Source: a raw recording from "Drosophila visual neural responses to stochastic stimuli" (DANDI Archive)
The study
The authors altered ion channel expression in single neuron types of the fly motion-detection circuit, to ask how the timing of excitatory and inhibitory inputs relates to the speed tuning of motion detection. Tm3 is an excitatory medulla input to T4, the direction-selective cells for moving light edges.

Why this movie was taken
It belongs to a set of recordings of visual responses in Tm3 axons, from control flies and flies with RNAi in Tm3 against a potassium channel (slowpoke) or a calcium channel (cacophony). This is a living female with slowpoke RNAi. One panel shows two-photon fluorescence (930 nm) of GCaMP6f in Tm3 axons in the optic lobe; it brightens as calcium rises. The session used visual stimuli, but what was shown during this clip, and when, is not stored. Horizontal stripes or uniform flicker are probably stray stimulus light. The clip is an excerpt (raw frames 9413-10192 of 11577), four raw frames averaged per frame, 195 frames over 0-59.69 s, assuming 13 Hz. It has 1 px smoothing, fixed contrast, gamma 0.9 and 2x enlargement. Frames appear already motion-corrected; bleaching is uncorrected. Scale is not recorded; orientation may be rotated or mirrored.

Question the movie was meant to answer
How does calcium in Tm3 axons vary over time during visual stimulation when slowpoke is targeted by RNAi, and does it differ from controls?

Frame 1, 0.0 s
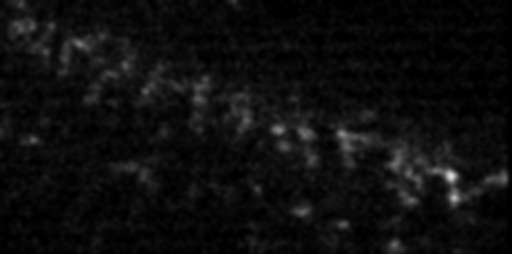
Tm3 neurons carry brightness increments through the medulla toward T4. From other work, Tm3 receives L1 input in layers M1 and M5 and signals in M9/10, and a sign inversion after L1 makes its calcium rise to light ON (PMC6845231); its processes in M10 do not line up with single columns (PMC5435463). Depolarization admits calcium through voltage-gated channels, including cacophony, and triggers acetylcholine release onto T4 dendrites. Slowpoke is a calcium-activated potassium channel that normally helps repolarize the membrane; knocking it down could prolong or reshape calcium transients, and so the timing of excitation reaching T4. GCaMP6f reports that calcium, though its own kinetics smooth fast changes.

Here the Tm3 processes form an oblique band of repeated clusters of bright varicosities joined by thin neurites, probably terminals of neighbouring Tm3 cells within one medulla layer. A sparser row of boutons runs roughly parallel, perhaps a second layer or axons. Most terminals are dim, especially the arched and branched ones at one end of the band, while a hooked terminal and its neighbours at the opposite end are brighter. That could mean higher calcium there, but denser neurite, more indicator or better focus would look the same. One frame gives no baseline, so whether any terminal is responding remains open.

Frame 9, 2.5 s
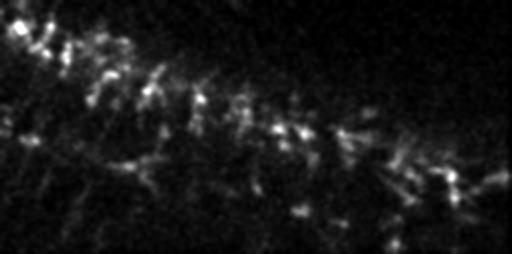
Calcium is now rising in Tm3 terminals along the whole band at once, most steeply in those that started dim. They sank slightly to a low at 1.5 s, then brightened clearly by 2.2 s, and by 2.5 s the arched end reaches about three times its starting signal. The arched and branched terminals kept their shape and place while the empty tissue beside the band stayed dark, so stray light or a large focus shift is unlikely. The parallel row of boutons and the thin neurites below the band also brighten.

Terminals at the hooked end rise too, to about one and a half times their starting level, so they respond as well, from a brighter rest. Probably a brightness increment depolarized Tm3 and opened voltage-gated calcium channels, more strongly in terminals viewing one part of the scene. Without the stimulus record, spontaneous or state-dependent activity remains possible. The rise alone does not reveal an effect of slowpoke loss; that needs the decay and control flies.

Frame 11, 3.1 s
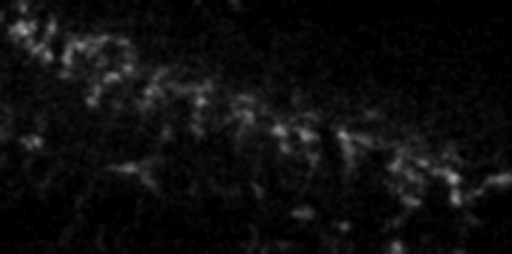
Calcium in the Tm3 terminals is now falling along the whole band at once, ending the rise seen at 2.5 s. The decline is slight by 2.8 s and steep by 3.1 s, when the arched and branched terminals lose nearly half their brightness and the parallel boutons and thin neurites fade too. Closing calcium channels, buffering and pumping probably clear the terminals, and acetylcholine release onto T4 would be expected to fall. Stray stimulus light in the empty tissue is also at its faintest so far at 3.1 s, so a light decrement probably withdrew the drive, though adaptation could contribute.

The hooked end also dims, so its signal was not all fixed indicator density. The tissue shifts very slightly in this frame, so movement may exaggerate the drop. If calcium did fall, slowpoke knockdown did not prevent recovery within about half a second; whether it slowed it cannot be judged without controls, and GCaMP6f itself limits the apparent decay.

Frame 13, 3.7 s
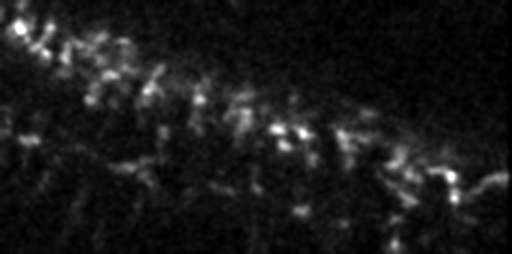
Calcium in the Tm3 terminals is climbing again along the whole band, within about half a second of the low at 3.1 s. By 3.4 s the arched terminals and their neighbours keep their outlines yet brighten, as expected if calcium channels reopened. By 3.7 s boutons along the whole band are brighter still; the hooked end now exceeds its 2.5 s level, while the arched end only nearly regains its own. Individual boutons stand out more clearly and thin neurites appear below the band, much as they did at the first peak.

The tissue has returned to its earlier position, which may add a little to the rise, but the different balance between the two ends is not what a uniform focus change would give. A renewed brightness increment reaching many terminals would explain the shared rise, although spontaneous or state-dependent drive remains possible. The terminals' quick return to high signal suggests they remain excitable with slowpoke targeted, but says nothing yet about altered kinetics.

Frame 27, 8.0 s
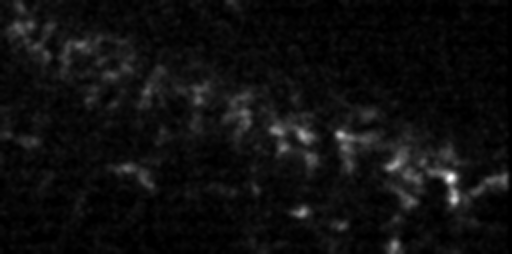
Calcium in the Tm3 terminals stays raised for several seconds but fluctuates strongly, then falls in sequence along the band. Brief peaks at 5.5 and 6.2 s alternate with dips at 5.2, 5.8 and 6.8 s, and the hooked end climbs above its 3.7 s level. At 7.4-7.7 s the arched and branched terminals are already falling while the middle and hooked-end terminals briefly rise; by 8.0 s the arched end has lost most of its signal and the hooked end is still fading. The clusters stay recognisable in place, so a focus shift cannot explain these opposite changes.

The terminals that rose most at 2.5 s have returned to the starting pattern. Stray light in the dark tissue also flickered during the raised period and has now steadied, so repeated light increments probably drove the bouts and the flickering stimulus probably ended. The brief hooked-end rise could then be a response to the change back to steady light in that part of the scene. GCaMP6f blurs rapid inputs together; without stimulus timing and controls, any prolongation after slowpoke loss cannot be separated.

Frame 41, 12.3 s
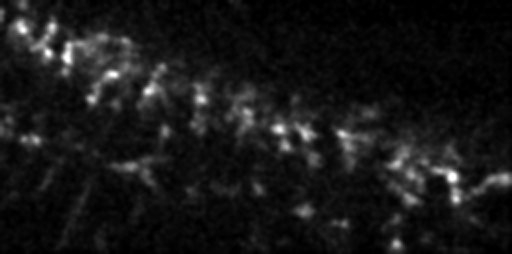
Calcium in the Tm3 terminals stays low for about four seconds, then surges within 0.3 s, between 12.0 and 12.3 s. Until then the arched and branched terminals only flicker weakly, with low points near 10.2 and 12.0 s and no sustained trend. At 12.3 s they brighten nearly threefold along the same outlines, as do neighbouring clusters, the nearest boutons of the parallel row and the thin neurites below. The rise shrinks along the band, but the hooked end still gains by more than half.

The arched end again responds most, as at 2.5 s, so the same terminals have probably been driven again. A brightness increment in their part of the scene, opening calcium channels together, fits best; the newly clear neurites allow a small focus contribution. The quiet interval shows that, with slowpoke targeted, these terminals can hold low calcium yet still respond quickly. It favours renewed input over lasting hyperexcitability, but any slowpoke effect on kinetics needs controls.

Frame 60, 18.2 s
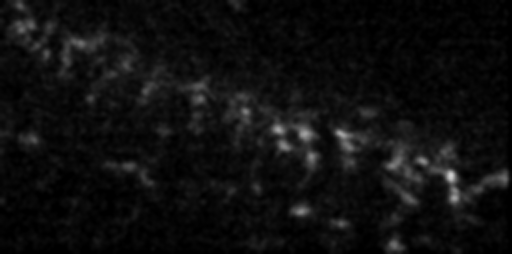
Calcium in the Tm3 terminals stays raised for about five seconds but rises and falls repeatedly before sinking back to a low. The arched and branched terminals dim by 12.9-13.2 s, rebound from 13.5 to 14.2 s, dim again by 15.1 s, partly recover at 15.7-16.6 s, then fade through 17.2 s. At 17.5 s the two ends part: the middle and hooked-end terminals flare by about a third and stay bright through 17.8 s, while the arched end keeps falling. Both have dropped by 18.2 s.

This pattern favours repeated excitatory input, with clearance between bouts, over one prolonged depolarization. The arched end's successive peaks weaken, perhaps through adaptation or weaker stimulation. The same handover from arched to hooked end closed the first raised period, at 7.4 s, so it is probably tied to how the stimulus ends rather than to chance. The clusters do not move or lose their outlines, so clearance explains the drop. With slowpoke targeted, the terminals recover partly within about a second, but without controls, slower clearance cannot be ruled out.

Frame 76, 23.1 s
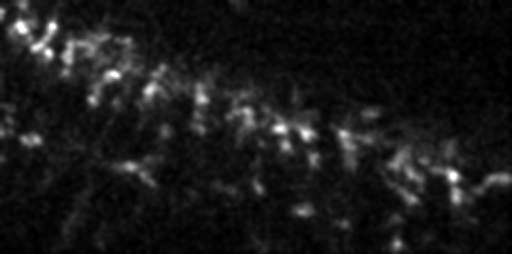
Calcium in the Tm3 terminals stays low for more than three further seconds, then climbs again, led by the end that led the earlier surges. The whole band, including the hooked end, is faintest around 20.0-20.6 s and has only partly recovered by 21.5 s. The arched and branched terminals then brighten along the same outlines by 22.2 s and about threefold by 23.1 s, joined by the middle clusters, nearby boutons of the parallel row and thin neurites below. The hooked end rises more modestly, to about one and a half times its resting level.

This is the third surge, beginning roughly ten seconds after the second, as the second did after the first; the two large falls, at 8.0 and 18.2 s, are similarly spaced. Such regularity makes a repeating visual stimulus, probably several seconds of drive followed by a pause, more likely than spontaneous activity, and stray light again flickers when calcium is raised and is steadier between. With slowpoke targeted, the terminals still return to low calcium between episodes and respond again strongly; whether their kinetics differ still needs controls.

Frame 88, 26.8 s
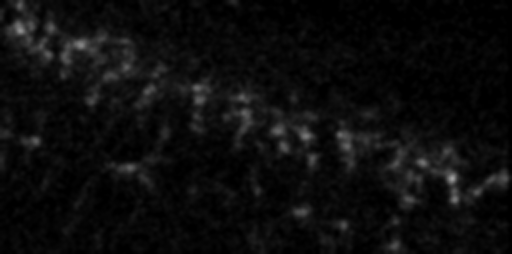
Calcium in the Tm3 terminals peaks around 23.1-23.7 s, when thin neurites below the band are also clearest, then declines unevenly. It sags through 24.9 s, dips sharply at 25.8 s, rebounds strongly in the arched and branched terminals at 26.2 s, and then falls across the whole band to a low at 26.8 s. The weakening peaks probably reflect adaptation or weakening input; the dips suggest that excitatory drive was briefly withdrawn, leaving clearance to dominate.

Both ends fall together at 26.8 s, unlike at 7.4 and 17.5 s, when the hooked end brightened as the arched end fell. The tissue shifts only slightly, and the equally abrupt dip at 25.8 s began from a similar position to the peaks, so a loss of drive probably explains most of the drop. It comes less than nine seconds after the last large fall and without the hooked-end flare that closed the first two episodes, so it is more likely a dip within the episode than its end. A slowpoke effect on decay remains untestable without controls.

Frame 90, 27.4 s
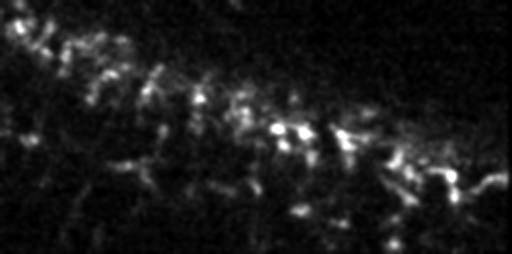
Calcium in the Tm3 terminals is surging again within about 0.6 s of the low, so the fall at 26.8 s was probably a brief dip within the third episode rather than its end, and it does not argue against a roughly ten-second rhythm. Boutons across the band nearly double by 27.1 s. The arched end then gains little more, while the middle and hooked-end terminals climb by about two thirds through 27.4 s, to their highest signal so far.

That order suggests two steps: a shared re-excitation of the whole band, then extra calcium entry in the end that had responded more weakly at each surge. A branched neurite below the arched end brightens in the first step but barely in the second, which argues against a general brightness or focus change. Probably the light changed next in the hooked end's part of the scene, as may have happened at 7.4 and 17.5 s. With slowpoke targeted, terminals can evidently be driven again quickly after a dip, as at 3.4 s; whether faster or slower than controls remains unknown.

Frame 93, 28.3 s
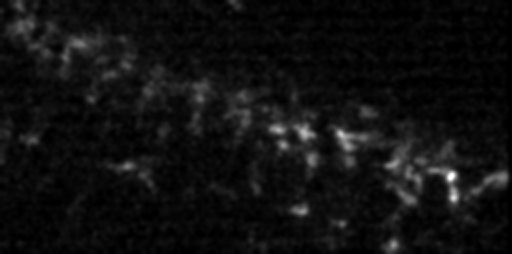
Calcium in the Tm3 terminals is falling again across the band, but not everywhere at once. Terminals at the arched end dim first, losing about a third by 27.7 s, while the middle and hooked-end terminals stay near their peak, though display saturation could hide an early decline there. The middle and hooked-end terminals fade by 28.0 s and lose nearly half their signal by 28.3 s, when the hooked terminal remains among the brightest, as at 8.0 and 18.2 s.

The middle boutons keep their outlines and spacing, so calcium clearance after weakened drive explains this better than a focus shift. The lag of about half a second between the ends is the third such handover, about ten seconds after the one at 17.5 s. It suggests that drive ends later, or is briefly renewed, for the hooked end each time the stimulus stops.

This supports the repeating rhythm if calcium now stays low; another brief dip remains possible. With slowpoke targeted, substantial decay still occurs in under a second, but controls are needed to judge its speed.

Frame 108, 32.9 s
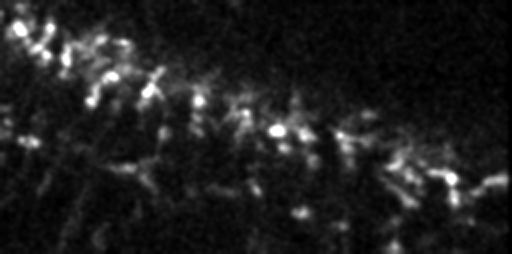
Tm3 terminals stay at low calcium for almost four seconds, then surge together between 32.3 and 32.9 s, so the fall at 28.3 s did end the third episode. A weak recovery near 30.8 s fades, and the band is dimmest around 32.0 s. The arched and branched terminals, dim at 28.3 s, then brighten about fourfold along the same outlines. Middle clusters, neighbouring boutons and thin neurites below join in; the rise is smallest at the hooked end, where signal still about doubles from a brighter rest.

This fourth surge follows the third by about ten seconds, strengthening the case for a repeating stimulus whose light increments depolarize Tm3 and reopen its calcium channels. As at 2.5 s, the terminals that start dim rise most.

With slowpoke targeted, the terminals still rest between episodes and respond strongly without obvious run-down; altered kinetics remain untestable without controls.

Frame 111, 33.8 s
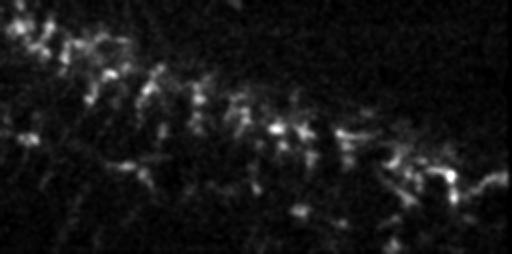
Calcium in the Tm3 terminals is easing off its fourth peak rather than collapsing. The arched and branched terminals dim most between 32.9 and 33.2 s, then fade more slowly to 33.8 s, still well above their low at 32.0 s. Middle columns and nearby parallel boutons sag with them, while the far end loses less.

The terminals largely keep their outlines, and the branched neurite below the band stays distinct, so reduced calcium entry explains most of the dimming. A thin beaded process emerging below one column suggests a small focus change as well. Probably the initial excitation of Tm3 adapts or its input weakens, letting clearance slightly outpace entry; known transient responses to brightening would fit. A dip also followed the second surge, at 13.2 s, so this may be a pause before renewed drive rather than the episode's end.

With slowpoke targeted, calcium does not stay locked at its peak, but whether this early decay is slowed needs controls.

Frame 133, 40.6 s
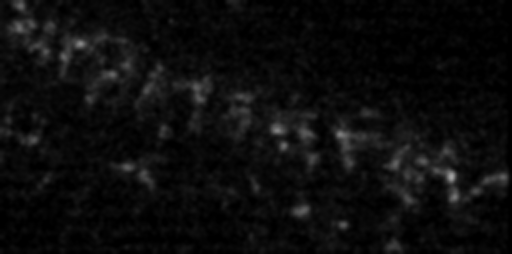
Calcium in the Tm3 terminals recovers from the 33.8 s dip, then falls to a low that lasts through 40.6 s, so that dip was a pause within the fourth episode. By 34.8 s the arched and branched terminals rebound, as do the middle clusters, and the hooked end is as bright as at its opening peak; both stay raised to about 36 s. The arched end then fades, while the middle and hooked-end terminals brighten once more at 37.5 s. The arched end is at its floor by 37.8 s, the hooked end only by about 38.8 s.

Renewed excitation probably reopened calcium channels before drive was withdrawn and clearance dominated. Large falls near 8.0, 18.2, 28.3 and now 38 s strongly support a stimulus repeating about every ten seconds, and each has begun with the arched end falling while the hooked end briefly brightens. The hooked end's clear changes show that its signal includes changing calcium, not just resting brightness. With slowpoke targeted, the terminals again return to low calcium; whether they do so more slowly needs controls.

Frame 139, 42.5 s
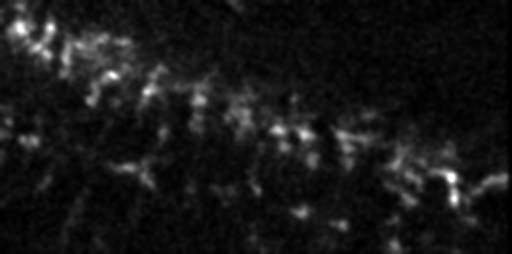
Calcium in the Tm3 terminals stays low until 42.2 s, then surges within about 0.3 s, opening a fifth episode. During the wait, terminals only flicker, faintest at 40.6 s and dipping again near 41.5 s. By 42.5 s the arched and branched terminals brighten about two and a half fold along the same outlines, and middle clusters, nearby parallel boutons and thin neurites below join in. The hooked far-end terminal also brightens, though proportionally less because it rests brighter.

Surges near 2.5, 12.3, 22-23, 32-33 and now 42.5 s keep a rhythm of about ten seconds, which a repeating stimulus explains far better than spontaneous activity. Probably a brightness increment depolarizes Tm3 in many terminals together and reopens their calcium channels. The abruptness, after a pause with little sign of build-up, suits a sudden change in input. The unchanged outlines leave little room for a focus artefact.

With slowpoke targeted, terminals still rest for about four seconds and respond briskly on the fifth cycle; whether onset or decay is altered needs controls.

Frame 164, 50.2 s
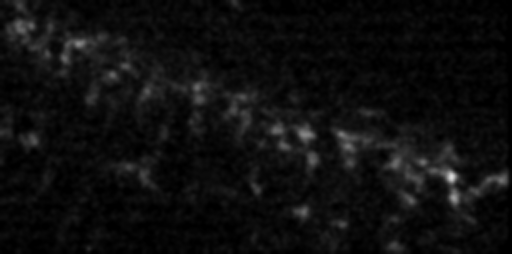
Tm3 terminals share several bouts of calcium entry and then part company, with the hooked end flaring as the arched end falls. Calcium dips along the whole band by 43.1 s, climbs to the episode's highest shared peak at 44.3 s, drops again by 44.9 s, rebounds by 45.2 and 46.2 s, and dips once more at 46.8 s. At 47.4 s the hooked terminal, middle clusters and neighbouring parallel boutons more than double, staying bright through 47.7 s, while the arched and branched terminals recover only briefly and then fade. Both ends are low by 48.9 s and remain so at 50.2 s.

Opposite changes in terminals that keep their outlines argue against stray light or a uniform focus shift. The whole-band dips occur without visible displacement, so brief losses of drive probably cause them. Similar handovers came near 7.4, 17.5, 27.4 and 37.5 s, each about five seconds after onset, and stray light steadies around this time. Probably the stimulus lasts about five seconds, and its end brings a light change, or a release from inhibition, that excites the hooked end more.

With slowpoke targeted, terminals still drop from their strongest hooked-end signal within about 1.2 s; slowed decay cannot be judged without controls.

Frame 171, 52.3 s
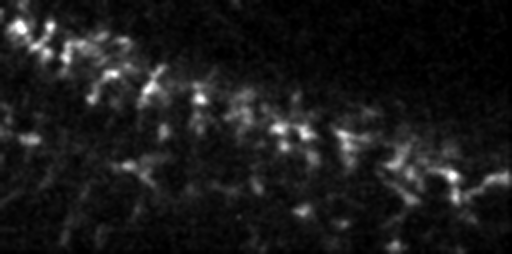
Calcium in the Tm3 terminals stays low through 52.0 s, with only weak flicker, then jumps within about 0.3 s to open a sixth episode. By 52.3 s the arched and branched terminals have brightened severalfold along outlines already visible at rest, and middle columns, nearby parallel boutons and thin neurites below join in. The hooked far-end terminal gains only modestly.

The surge comes about ten seconds after the one at 42.5 s, as a repeating stimulus predicts. Probably a sudden brightness increment depolarizes Tm3 and opens its calcium channels, with the visible rise limited partly by GCaMP6f and frame averaging. Since far-end columns flared strongly at 47.7 s, their weak response here more likely reflects a weaker increment in their part of the scene than poor excitability, though their higher resting signal also masks proportional change.

With slowpoke targeted, onset remains brisk on the sixth cycle without obvious run-down; whether its kinetics differ needs controls.

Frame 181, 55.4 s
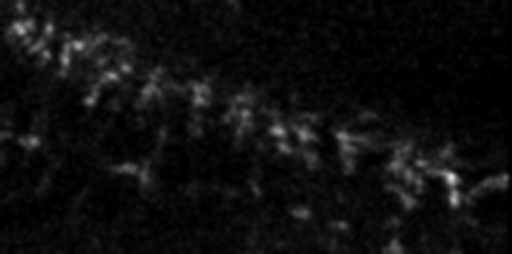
Calcium in the Tm3 terminals eases after the sixth onset, climbs to a second peak and then falls abruptly along the whole band. The arched and branched terminals peak at 52.6 s, dim to about half by 53.5 s, then recover quickly and nearly regain their opening brightness by 54.2 s, holding it to 54.8 s. Probably the first excitation adapts or weakens before renewed input reopens calcium channels. The hooked far-end terminal exceeds its 52.3 s level at that second peak, so later input may drive that end more strongly.

By 55.4 s all groups have lost much of their signal, only about three seconds after onset and well before the fall expected near 58 s. The tissue shifts very slightly here, which may deepen the drop, but equally deep dips at 43.1 and 46.8 s came without displacement, so a brief loss of drive is enough to explain it. A dip is likelier than the episode's end, especially as the hooked end fell with the arched end instead of flaring, but only a rebound would show that. With slowpoke targeted, the terminals still re-excite within an episode; decay speed needs controls.

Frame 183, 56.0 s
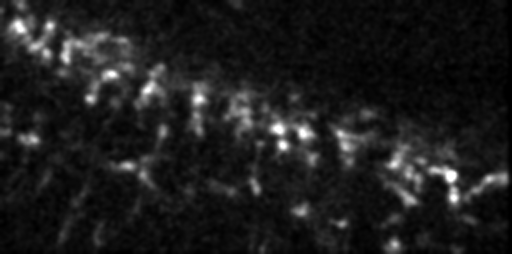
Tm3 terminals are bright again within about 0.6 s, so the fall at 55.4 s was a brief dip within the sixth episode, as suspected. Recovery is partial by 55.7 s and strong by 56.0 s, reaching both ends of the band, the parallel boutons and the thin neurites below.

Renewed calcium entry probably supplies most of this. The tissue returns by less than a bouton's width, which may sharpen the slanting neurites, but terminals have been equally bright when displaced as far, as at 32.9 s, and three middle boutons brighten far more than the adjacent cluster. Stray stimulus light is also strongest at 56.0 s, as expected if a light increment re-excited Tm3.

Similar whole-band dips at 3.1, 26.8, 43.1, 46.8 and 55.4 s fall at different points in the roughly ten-second cycle, but all lie within raised periods, when stray light also flickers. That fits brief light decrements in an irregular stimulus better than occasional movement by the fly. Their rapid falls and rebounds therefore probably include real calcium clearance, though unknown stimulus timing leaves them poor measures of any slowpoke effect.

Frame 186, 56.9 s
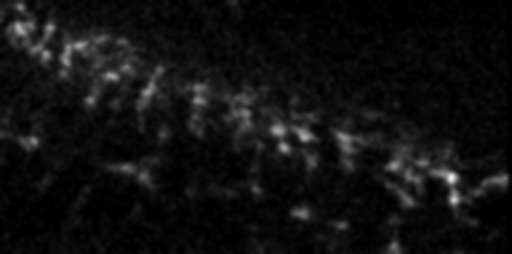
Calcium in the Tm3 terminals peaks briefly at 56.3 s and then falls across the band through 56.9 s. The middle columns brighten a little more first, so renewed calcium entry probably contributed to the rebound. They then lose about half their signal in about 0.6 s, and the arched and branched terminals and parallel boutons dim with them. The hooked far-end terminal also fades but remains among the brightest.

The three middle boutons keep their outlines and spacing, and most of the fall has occurred by 56.6 s, before a slight tissue shift at 56.9 s. Reduced excitatory drive, letting buffering and pumping outpace calcium entry, therefore explains this better than movement, though the shift may add a little.

The fall comes about a second before the cycle predicts, and both ends fall together without the hooked-end flare that has closed earlier episodes, so another dip within the episode is likelier than its end. With slowpoke targeted, decay is still substantial within a second, but controls are needed to judge its speed.

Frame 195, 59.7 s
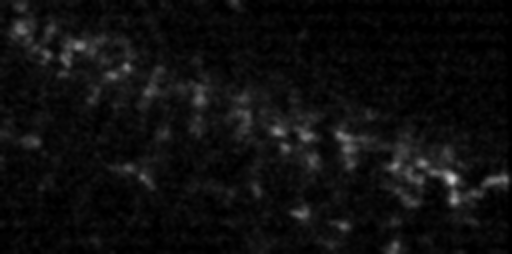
Calcium in the Tm3 terminals rebounds once more and then falls to a low, so the drop at 56.9 s was another dip and the sixth episode ends only afterwards. By 57.2 s the arched and branched terminals, middle clusters, parallel boutons and thin neurites brighten together. The arched and branched terminals already fall at 57.5 s, when the middle and hooked-end boutons rise further; the arched end is near its floor by 57.8-58.2 s, and the hooked end drops by 58.5 s. The band stays low through 59.7 s with only weak flicker.

This staggered loss has closed every episode, about five seconds after its onset, as stray light becomes steadier. It suggests that the stimulus lasts about five seconds and that its end affects the hooked end differently, perhaps through a late light increment in that part of the scene. The end falls where the ten-second cycle predicts. Outlines largely persist, so calcium clearance explains the low better than movement.

Across six episodes, Tm3 terminals with slowpoke targeted repeatedly respond and return to low calcium without obvious run-down. Whether their timing differs from controls remains unanswered here.

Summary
Tm3 neurons relay brightness increments to T4. From other work, Tm3 calcium rises to light ON (PMC6845231); depolarization opens calcium channels in its terminals and drives acetylcholine release, while slowpoke normally helps repolarize the membrane. Here GCaMP6f shows calcium rising together along a band of Tm3 terminals in six episodes, with onsets near 2, 12.3, 22, 32.6, 42.5 and 52.3 s. Within episodes calcium dips and rebounds along the whole band, as at 3.1, 26.8, 43.1 and 55.4 s. Stray stimulus light in the dark tissue flickers during the episodes and is steadier between them, and the calcium partly follows it, so an irregular stimulus of about five seconds repeating every ten probably drives the rhythm. The dips mostly look like brief losses of drive; slight tissue shifts do not predict them. The arched end responds most at each onset. About five seconds later (7.4, 17.5, 27.4, 37.5, 47.4 and 57.5 s) the hooked end brightens or holds as the arched end falls. Terminals then rest for about four seconds. Resting levels stay similar throughout, so there is no obvious run-down.

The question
This movie answers the question partly. With slowpoke targeted, calcium in Tm3 terminals cycles about every ten seconds: low at 0.0, 28.9, 50.2 and 59.7 s, high at 12.3 s. The terminals jump within about 0.3 s at 12.3, 42.5 and 52.3 s, fluctuate within each episode, and lose most of their signal within about a second at its end. Slowpoke loss therefore leaves them neither silent nor locked at high calcium. A control recording from the same dataset shows a similar ten-second alternation, and its final falls look alike: about half the signal remains after 0.3 s and about a quarter after 0.6 s, against a half and a sixth here. That shows no gross slowing but does not settle the comparison. It is one control fly with a poorer image, stimuli are not aligned, knockdown is not measured, and GCaMP6f kinetics and frame averaging could hide modest changes in timing.

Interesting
1. The two ends of the band hand over at the close of every episode: the hooked end flares or holds while the arched end falls, most strongly at 27.7 and 47.7 s. A light increment in the hooked end's part of the scene as the stimulus stops, or release from inhibition, could cause it. I am confident of the pattern, less of the cause. Mapping each terminal's receptive field and aligning responses to the stimulus would test it.

2. Hooked-end terminals stay brighter between episodes (0.0, 50.2 s) and gain proportionally less at onset. They may hold higher resting calcium, or simply contain more indicator or denser neurite. The pattern is clear, its cause uncertain. A calcium-insensitive red marker or lifetime imaging would separate these.

3. Thin neurites below the band brighten with the terminals (12.3 s), so calcium may also enter along the axons, perhaps more readily without slowpoke. I am only moderately sure, because focus affects their visibility and their identity is unconfirmed. Volumetric imaging with a structural marker in control, slowpoke and cacophony RNAi flies would test it.

